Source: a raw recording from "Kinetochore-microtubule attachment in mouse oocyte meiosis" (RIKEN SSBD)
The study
The authors ask how the stability of kinetochore-microtubule attachments is regulated over space and time during meiosis I in mouse oocytes, looking at Aurora B/C kinases and the phosphatase PP2A.

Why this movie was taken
It is one of several recordings of oocytes expressing a PP2A regulatory subunit, B56 here and B55 in a companion set, presumably to compare their localization. Nobody chose it for what it shows. One oocyte is filmed by confocal microscopy; no drug treatment is stated. Left: fluorescence, a maximum projection of 17 planes 1.5 µm apart, so depth is lost; green is B56 fused to three mEGFPs, magenta is H2B-mCherry (chromosomes). Right: transmitted light, middle plane only. 66 frames, about 15 min apart, 0 to 976 min; field 30 µm, 0.068 µm per original pixel. The stage at the first frame is not recorded. Whole-field jumps are probably microscope re-centring. Images are smoothed, gamma 0.8, with fixed contrast per channel for this movie, so weak signal can be mostly background; bleaching is uncorrected. Two frames are missing and black.

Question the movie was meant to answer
Where is the B56 fusion in the oocyte, and does its location or intensity relative to the chromosomes change over the recording?

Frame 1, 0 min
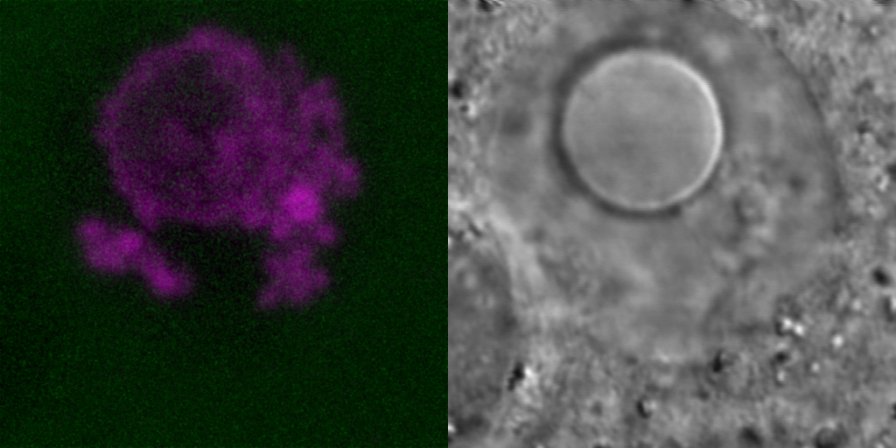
This mouse oocyte is still in prophase I arrest: its nucleus, the germinal vesicle, is intact, with a smooth boundary against the granular cytoplasm in transmitted light and a single round nucleolus about 10 µm across. H2B-mCherry shows chromatin forming a shell around that nucleolus, with brighter clumps beside it that may be condensed, pericentromere-rich regions. This resembles the "surrounded nucleolus" arrangement that, in other work, marks fully grown oocytes competent to resume meiosis.

On resumption, CDK1 activation normally breaks down the nuclear envelope, chromosomes condense into bivalents, and a spindle assembles over several hours without centrioles. Aurora B/C phosphorylates kinetochore proteins and weakens their grip on microtubules, allowing wrong attachments to be released. PP2A opposes this, and its B56 subunits direct it to targets; in other cells BubR1 recruits PP2A-B56 to kinetochores, and shugoshin recruits it to centromeres, where it also protects cohesin. The recording asks where and when B56 gathers near the chromosomes.

For now B56-3mEGFP is faint and diffuse in the cytoplasm, somewhat weaker in the nuclear region, with no focus on the chromatin. The nuclear envelope probably keeps much of it out, but the signal is close to background, so weak nuclear or chromatin-bound B56 cannot be excluded.

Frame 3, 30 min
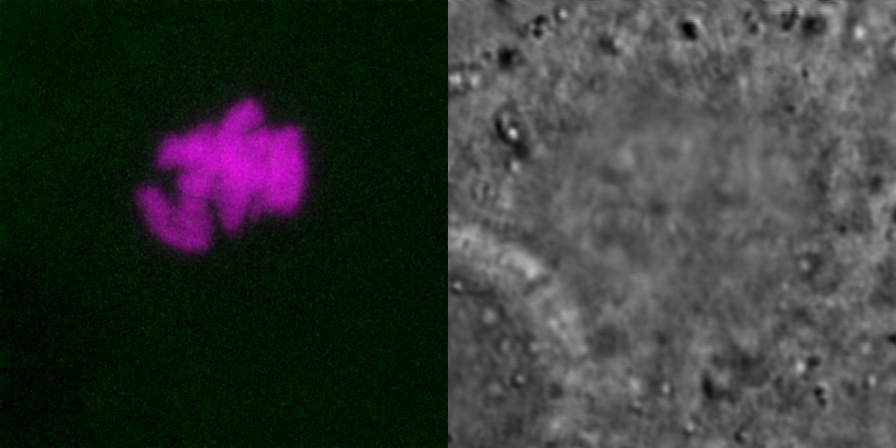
The oocyte has resumed meiosis. Its nuclear envelope broke down within the first 15 min: by then the germinal vesicle's sharp boundary and the nucleolus were gone, leaving a smooth, organelle-poor patch of former nucleoplasm. This probably reflects rising CDK1 activity, which dismantles the lamina, envelope and nucleolus and activates condensins.

The chromatin first drew in from about 19 to 11 µm across, still keeping a trace of the shell that surrounded the nucleolus. By 30 min it had resolved into thick, rod-like arms within a crowded cluster, as expected for bivalents in early prometaphase. H2B-mCherry brightens mainly because the same histones are packed more tightly, though continued synthesis of the fusion could add to it.

B56-3mEGFP no longer looks depleted in the former nuclear region, consistent with the cytoplasmic and nuclear pools mixing. It forms no visible foci on the chromosomes, so entry alone does not produce detectable enrichment, although weak kinetochore or centromere binding could be lost in the background.

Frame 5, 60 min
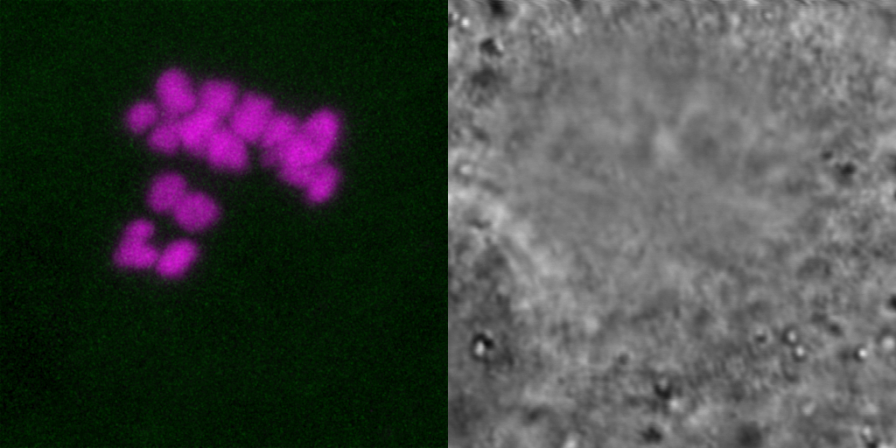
The bivalents have separated from one another and are spreading outward, as expected when a spindle begins to assemble among them in early prometaphase. The crowded cluster, about 11 µm across, has opened into a bent, discontinuous band spanning roughly 15 µm, with a few bivalents set apart from the rest. The thick arms have shortened into compact bodies about 2-3 µm across, consistent with continuing condensin-driven compaction. Some still overlap in projection, so the 20 expected bivalents cannot all be counted.

In other mouse oocyte work, microtubules growing around the chromosomes form a ball and carry them to its surface, where they later gather into a belt. The open curve fits an early stage of that process, but microtubules are unlabelled here, so this is a guess. The bivalents still lie within the organelle-poor former nuclear region.

B56-3mEGFP remains faint and diffuse. Even with individual bivalents resolved, no centromere or kinetochore foci rise above the noise, so any recruitment at this stage is below detection.

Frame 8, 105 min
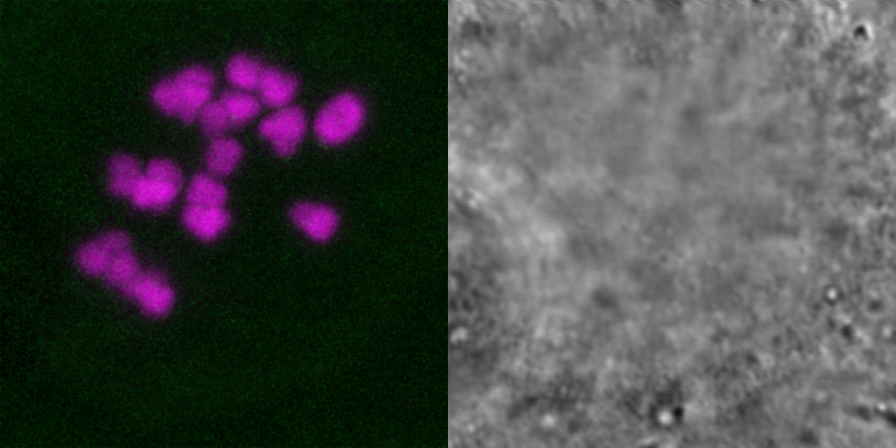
The bivalents keep moving apart, as would happen if a growing microtubule ball were pushing them outward in prometaphase. Most of the separation came early: by 75 min the dense band had opened into two loose rows with a group apart. Since then the bivalents have rearranged more gradually into a scattered array about 19 µm across, up from 15 µm. Several now stand alone, and no belt or metaphase plate has formed.

In other mouse oocytes, early spreading relies largely on microtubules and motors acting along chromosome arms, before kinetochores hold stable end-on attachments. That could explain the lack of alignment here, but neither microtubules nor attachments are visible. Because depth is collapsed, the scatter could be bivalents on the surface of a ball or spread through its volume.

B56-3mEGFP is still almost entirely diffuse and showed no foci through 90 min. At 105 min one or two very faint points lie over the bivalents, just above noise, and these could be the first recruitment. Most of the dispersal therefore happened before B56 was detectable on chromosomes, though this does not show that centromeres lacked PP2A-B56.

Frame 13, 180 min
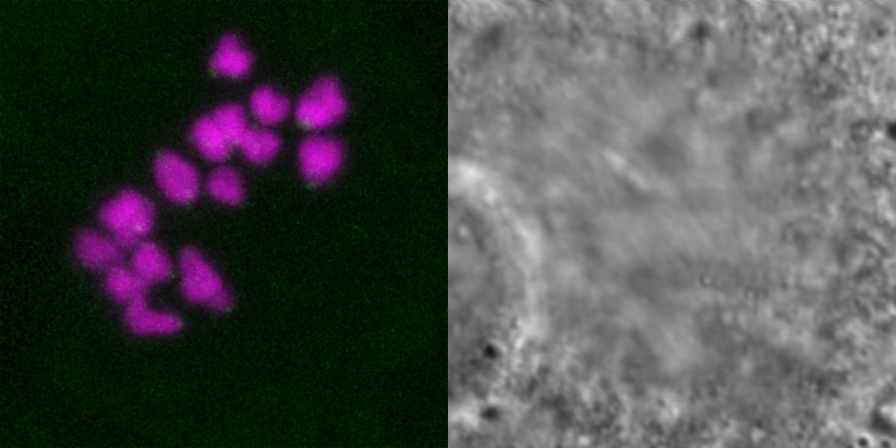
The bivalents are beginning to gather toward a common belt, and B56 is now detectable on many of them. The array keeps a length of about 20 µm but tightens into an oblique band. Most of this happens by 150 min, as the outlying bivalent moves back toward the others and joins the edge of the band by 165-180 min. This fits a microtubule mass starting to organise chromosomes around a spindle axis, but the band is loose and gapped, not a metaphase plate.

By 180 min several bivalents look tapered or elongated, perhaps because microtubules are pulling on their ends, though rotation in projection could also change their outlines.

B56 is recruited gradually. About six faint B56-3mEGFP points lie on the bivalents at 120 min, 14 at 150 min and 19 at 180 min, and they brighten as they multiply, while the diffuse signal around them does not rise. Bleaching could not create them, and their position at bivalent edges suggests kinetochores or centromeres, which are not marked here. In other cells, BubR1 and shugoshin recruit PP2A-B56 to these two sites (PMC6398977), so its accumulation could help stabilise attachments against Aurora B/C. Attachment state is not visible, and most B56 signal remains diffuse.

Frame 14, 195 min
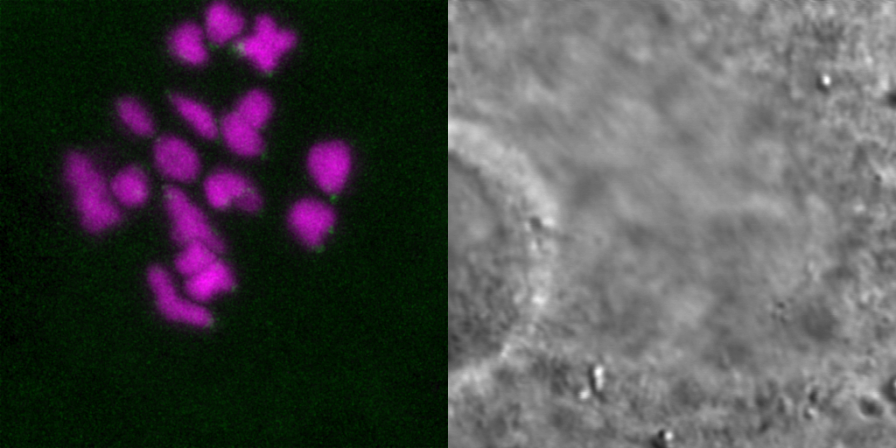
The bivalents are being reorganised and stretched, probably as the microtubule ball starts to become bipolar. The oblique band has opened into a broader array, with gaps among the central bivalents and two still standing apart at one side, so the gathering I reported at 180 min was not sustained progress toward a plate. Many bivalents have changed from rounded to spindle-shaped or tapered, and several long axes run roughly parallel, across the earlier band. That shared direction makes opposing forces along an emerging spindle axis likelier than rotation alone. Tumbling of the whole array could still contribute, and 15 min steps make individual bivalents hard to follow.

B56-3mEGFP points are somewhat clearer and lie at several bivalent tips, including pointed ends. Mouse chromosomes carry centromeres near one end, so this strengthens a kinetochore or centromere location, though the two cannot be separated here. The points remain faint and uneven between bivalents. Recruitment therefore accompanies stretching, but whether it stabilises attachments is not shown.

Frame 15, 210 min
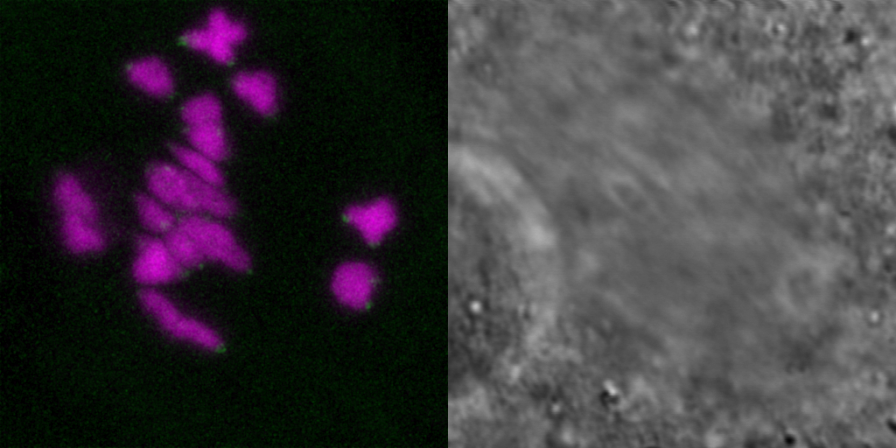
The spindle now appears to be bipolar enough to sort bivalents along a common axis. Centrally, several bivalents have closed up side by side, with their long axes nearly parallel and their pointed ends facing opposite directions, as expected if opposing microtubule pulls stretch them. The former nuclear region also shows faint oblique streaks in the same direction, probably spindle fibres. This strengthens the case for an emerging spindle axis over tumbling of the whole array.

Congression is incomplete. After allowing for the field shift, the two outlying bivalents moved roughly 4 µm farther from the group, approximately along that axis. They may be drifting toward a pole because their attachments are absent or unbalanced, though attachments are not visible.

B56-3mEGFP is not clearly brighter, but its points sit at two separate corners of an outlying, triangular bivalent. Two sites fit the bivalent's two homologous centromere regions, and their presence off the plate suggests that B56 recruitment does not require alignment.

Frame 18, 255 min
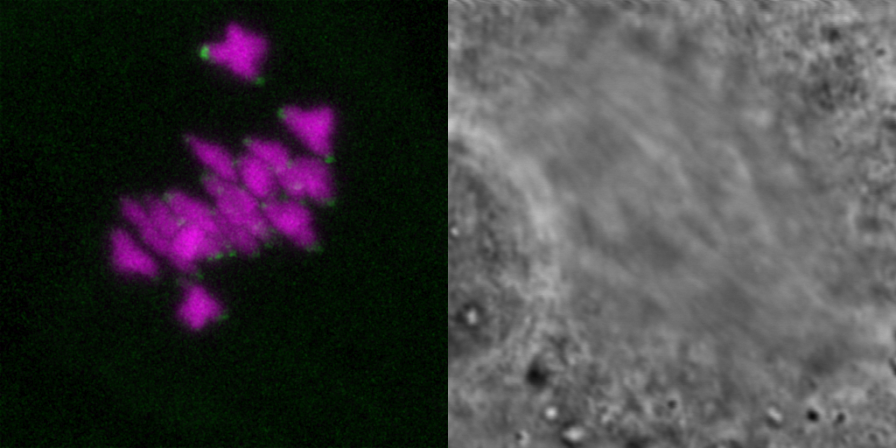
The spindle is now bipolar enough to gather most bivalents into a metaphase-like belt, so congression is well advanced. The belt, about 16 µm long, lies across the clearer spindle-like streaks, and many bivalents stretch along them. At 225 min the main group was still a loose array with two outliers, so most of the gathering fell in the next 30 min, which includes a missing frame.

The triangular outlier has probably been drawn to the belt's edge: a bivalent of matching shape sits there, with B56 points at two corners aligned along the spindle axis. The round outlier cannot be traced. One cross-shaped bivalent remains well off the belt, another less so on the opposite side.

B56-3mEGFP points are brighter and more numerous, many at tips on both faces of the belt, as expected for centromeres or kinetochores pulled toward opposite poles. The brightest is on the cross-shaped, off-belt bivalent. In other cells, poorly attached kinetochores recruit more BubR1-bound B56, but one example cannot establish that here.

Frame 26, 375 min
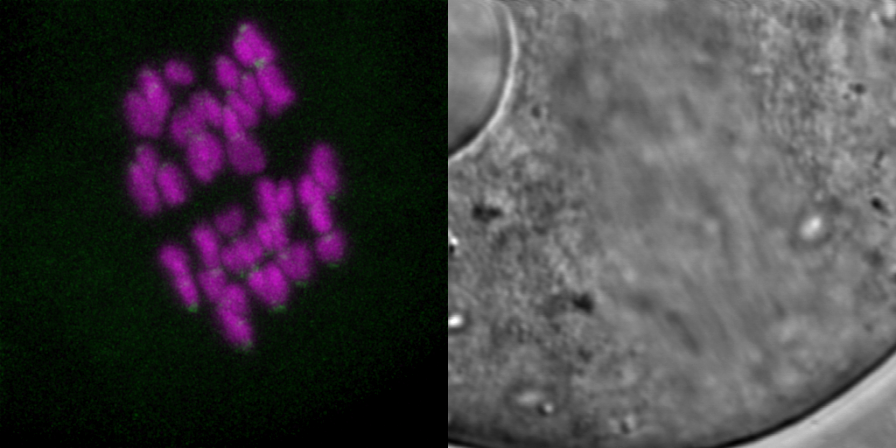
The oocyte has entered anaphase I: its homologous chromosomes separated between 360 and 375 min into two groups, with centres about 9 µm apart along the spindle axis. APC/C has probably activated separase, which cleaves arm cohesin, letting spindle forces part the homologs. Many chromosomes now appear as closely paired rods, as expected if sister chromatids stay joined near their centromeres.

Before this, the cross-shaped bivalent joined the belt's end by 300 min. Another stood apart on the opposite side at 330 min but was near the belt again by 360 min; the plate remained somewhat uneven. The oocyte's edge is now close, consistent with spindle migration to the cortex.

B56 kept accumulating while the bivalents were held at metaphase. The B56-3mEGFP on chromosomes nearly doubled between 255 and 345 min, with foci at tips on both plate faces. At anaphase it begins to fall: by 375 min it is about a third below its peak, yet more than 30 foci remain, biased toward the poleward side of the chromosomes. The diffuse signal did not change, so partial B56 release is likelier than bleaching. Checkpoint silencing and loss of BubR1 could explain it; remaining B56 may protect centromeric cohesin.

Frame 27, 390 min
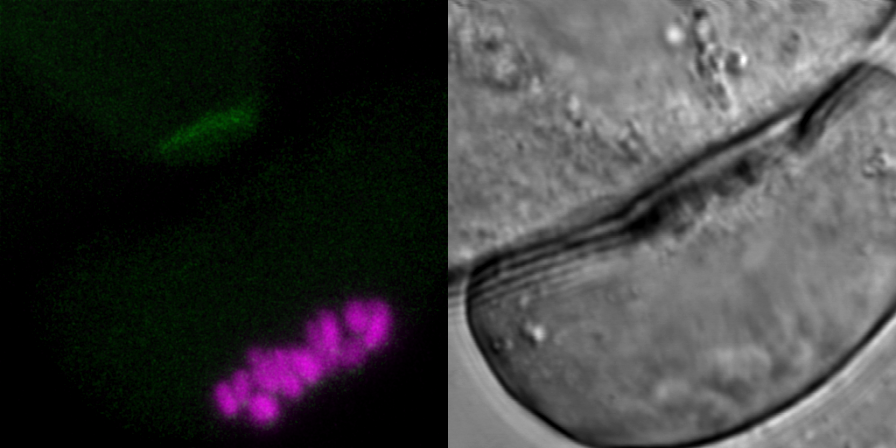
The oocyte appears to be dividing asymmetrically in late anaphase I. One homolog group has compacted into a row about 13 µm long near the outer cortex. A sharp, folded boundary now lies behind it, consistent with an actomyosin furrow cutting off a first polar body, though this compartment is unusually broad. The partner group has left the field and presumably stays in the oocyte, so the two sets have moved far beyond their earlier 9 µm separation, probably by spindle elongation.

B56-3mEGFP continues its anaphase loss from the chromosomes, but the loss is not complete: a weak row of points still runs along the cortical side of the homolog group. That is the pole-facing side, where kinetochores would lead. In addition, a new streak about 7 µm long lies near the boundary, parallel to the chromosome row and roughly 16 µm from it. It may be B56 on the central spindle or furrow; in other cells KIF4A works with PP2A-B56 at the anaphase central spindle (PMC7108865). The streak lies at the edge of the oocyte-side cytoplasm, slightly inside the midplane boundary, so cortical signal or projection overlap remains possible.

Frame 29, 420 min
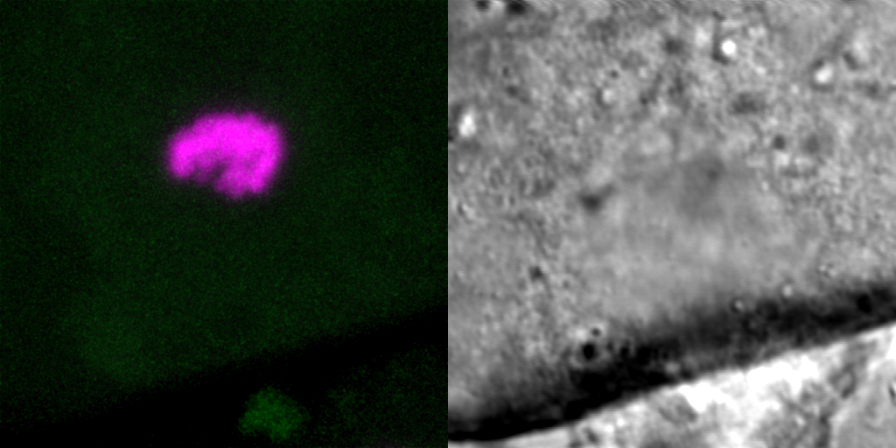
The oocyte is finishing its first meiotic division: the retained homolog set, back in view, has packed into a mass about 8 µm wide inside the granular oocyte, while by 405 min the polar body's row had broken into separate clumps, which leave the field by 420 min. The retained chromatin stays dense, with no visible nucleus around it, as expected for oocytes that go straight to meiosis II without an interphase.

B56-3mEGFP strengthens the midzone interpretation. Its streak shortened to a patch about 5 µm long by 405 min, then to a rounder, about 4 µm body lying between the two compartments, just on the polar-body side of the boundary. The ingressing furrow probably bundled the central spindle into a midbody, carrying B56 with it. A signal-poor band separates the cytoplasms, though membrane closure cannot be confirmed.

No B56 foci rise above background on the retained chromosomes. Any B56 protecting centromeric cohesin is therefore below detection. The smooth, organelle-poor zone between these chromosomes and the cortex is probably spindle remnant.

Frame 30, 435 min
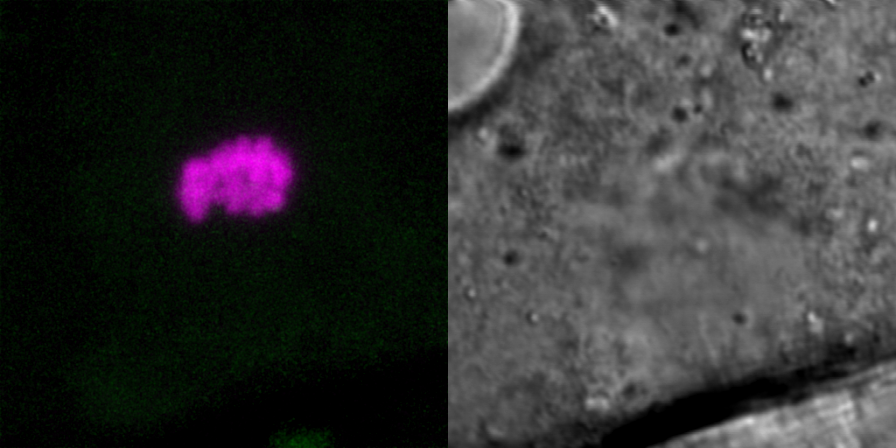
The oocyte is between its two divisions, and little has moved. Its retained chromosomes remain a condensed mass about 8 µm wide with no visible nuclear boundary around it, strengthening the case for direct passage into meiosis II. H2B-mCherry now shows a lumpier interior, so the chromosomes may be starting to loosen from one another, but they are not individually resolved.

The B56-3mEGFP body persists beyond the oocyte boundary, still about 18 µm from the chromosomes though partly cut off by the field edge. Fine streaks in the organelle-poor zone run toward the boundary near it. They are probably remaining central-spindle microtubules leading to the midbody, which supports the spindle-remnant reading, although microtubules are unlabelled.

Diffuse B56 signal is lower than at 420 min, but the transmitted-light view has also changed, so a focus shift is as likely as loss of protein. Against this lower background two or three very faint B56 points lie on the chromosome mass, where none was detectable at 420 min. They may be the first renewed recruitment for meiosis II, but a weak signal that the brighter cytoplasm hid earlier is also possible.

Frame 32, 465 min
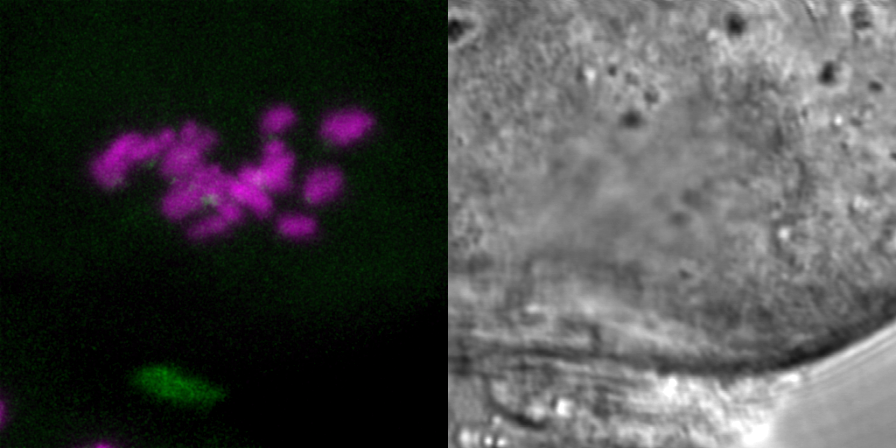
The oocyte has moved into early prometaphase II: its retained chromosomes are breaking apart into individual bodies and spreading, probably pushed by microtubules of a newly assembling second spindle. The mass widened from about 8 to 11 µm by 450 min, when one chromosome hung free, then to 19 µm by 465 min, with several oval chromosomes, 2-4 µm long, standing alone. No nucleus formed in between, as expected if CDK1 activity is quickly restored. Each should be a pair of sister chromatids.

B56-3mEGFP has returned to the chromosomes. About ten foci already stand out at 450 min, while most chromosomes are still packed together, and a similar number lie on the spreading group at 465 min, probably at centromeres or kinetochores. Recruitment is therefore under way as soon as the mass loosens, whereas in meiosis I the first foci appeared about 45-60 min after the bivalents had dispersed. Kinetochores with few stable attachments may recruit BubR1-bound B56, but attachments are unseen.

The B56 body persists just outside the oocyte boundary, with polar-body chromatin beyond it, supporting the midbody reading. It is now elongated, about 6 µm, though it was cut off before.

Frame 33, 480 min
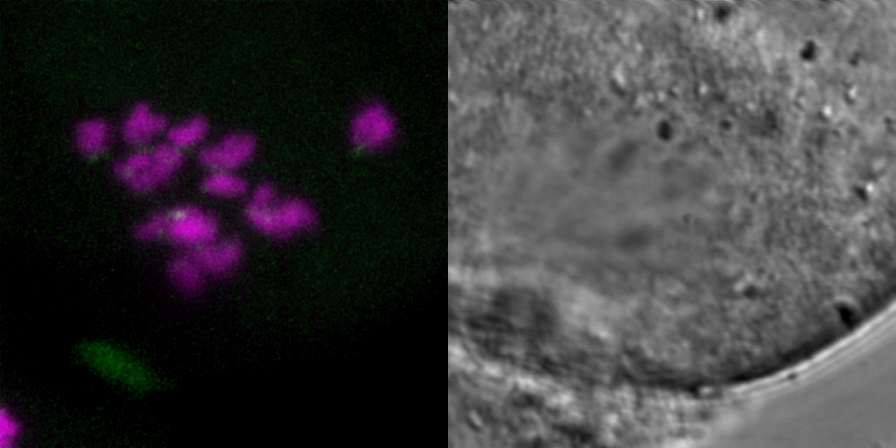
The oocyte continues through prometaphase II, with its chromosomes being pushed farther apart and no alignment yet. The joined band seen at 465 min has opened into about ten separate bodies or small clusters with clear gaps between them. The whole array now spans about 21 by 13 µm, up from 19 by 9 µm. One chromosome now stands roughly 6 µm clear of its nearest neighbour. A microtubule mass growing around the chromosomes would explain this spreading, as inferred for meiosis I, although rotation of the array could also widen it in projection. Some bodies are rounded or V-shaped, perhaps sister chromatids splayed at their arms or overlapping chromosomes.

B56 recruitment is slowly increasing. Most bodies now carry a weak B56-3mEGFP point, including the isolated one, with the brightest on a dense central body, and the total on chromosomes is about a third higher than at 465 min. Its presence on the isolated chromosome again suggests that recruitment does not require alignment. The putative midbody persists outside the boundary but looks dimmer, consistent with gradual B56 loss or a change in depth.

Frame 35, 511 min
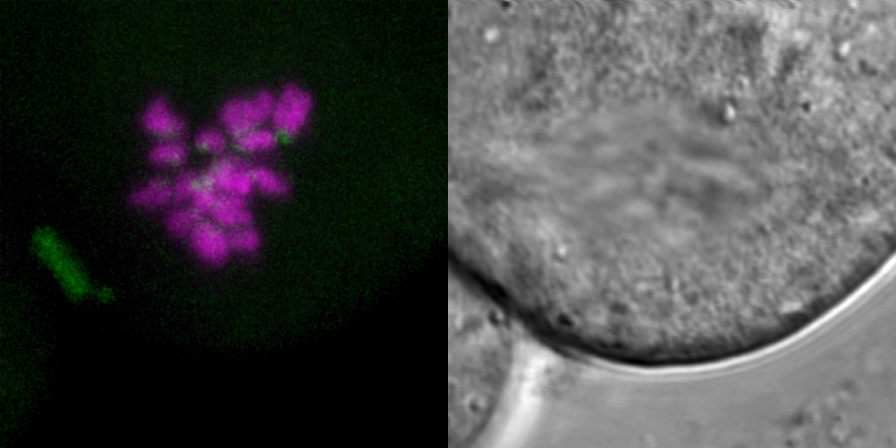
The oocyte has begun gathering its prometaphase II chromosomes, reversing the earlier spread. By 496 min the main group had closed into a cluster about 9 by 11 µm, with the loner still about 5 µm off. By 511 min a similar oval chromosome sits at the cluster's edge, so the loner was probably pulled in within 15 min. Rotation could contribute to the narrowing, but the new contact suggests real transport as the second spindle organises. No plate has formed.

B56-3mEGFP marks the loner's cluster-facing edge in every frame and is clearer from 496 min. If this is its centromere or kinetochore, the chromosome moved kinetochore-first, as expected when spindle microtubules capture it. More points now lie within the cluster, and the B56 on chromosomes has roughly doubled since 480 min without a matching rise in the diffuse signal. Recruitment is therefore increasing during gathering, not just persisting.

The putative midbody is bright again, a rod about 5-6 µm long at the oocyte–polar body contact, so its dimming at 480 min was probably depth rather than B56 loss.

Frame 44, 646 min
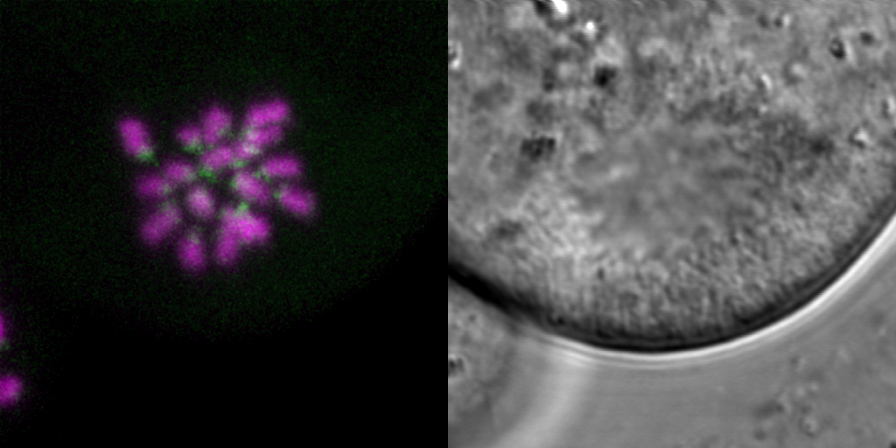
The oocyte has organised its meiosis II chromosomes into a rosette, probably a developing metaphase II plate seen nearly along the spindle axis. By 571 min two rows had formed with arms pointing outward. By 601 min they made a ring around a clear centre, which has since partly filled. The former spindle streaks now look like a rounded, organelle-poor patch, supporting an end-on view, though depth and bipolarity cannot be judged. Microtubules probably gather centromeres near the axis while pushing arms outward.

B56-3mEGFP accumulates on the chromosomes as they gather. The amount on them nearly triples between 511 and 646 min and already exceeds the metaphase I peak, while H2B-mCherry and the diffuse B56 barely change. The foci sit mostly at inward tips. One focus per tip fits the near-terminal centromeres of mouse chromosomes, and bi-oriented sister kinetochores could overlap along this viewing axis. Weaker B56 signal also begins to appear over the chromosome bodies. One chromosome has stood slightly apart since 601 min, its B56-marked end facing the group.

The putative midbody has been absent since 526 min. It may have been cut free, dismantled or moved out of view.

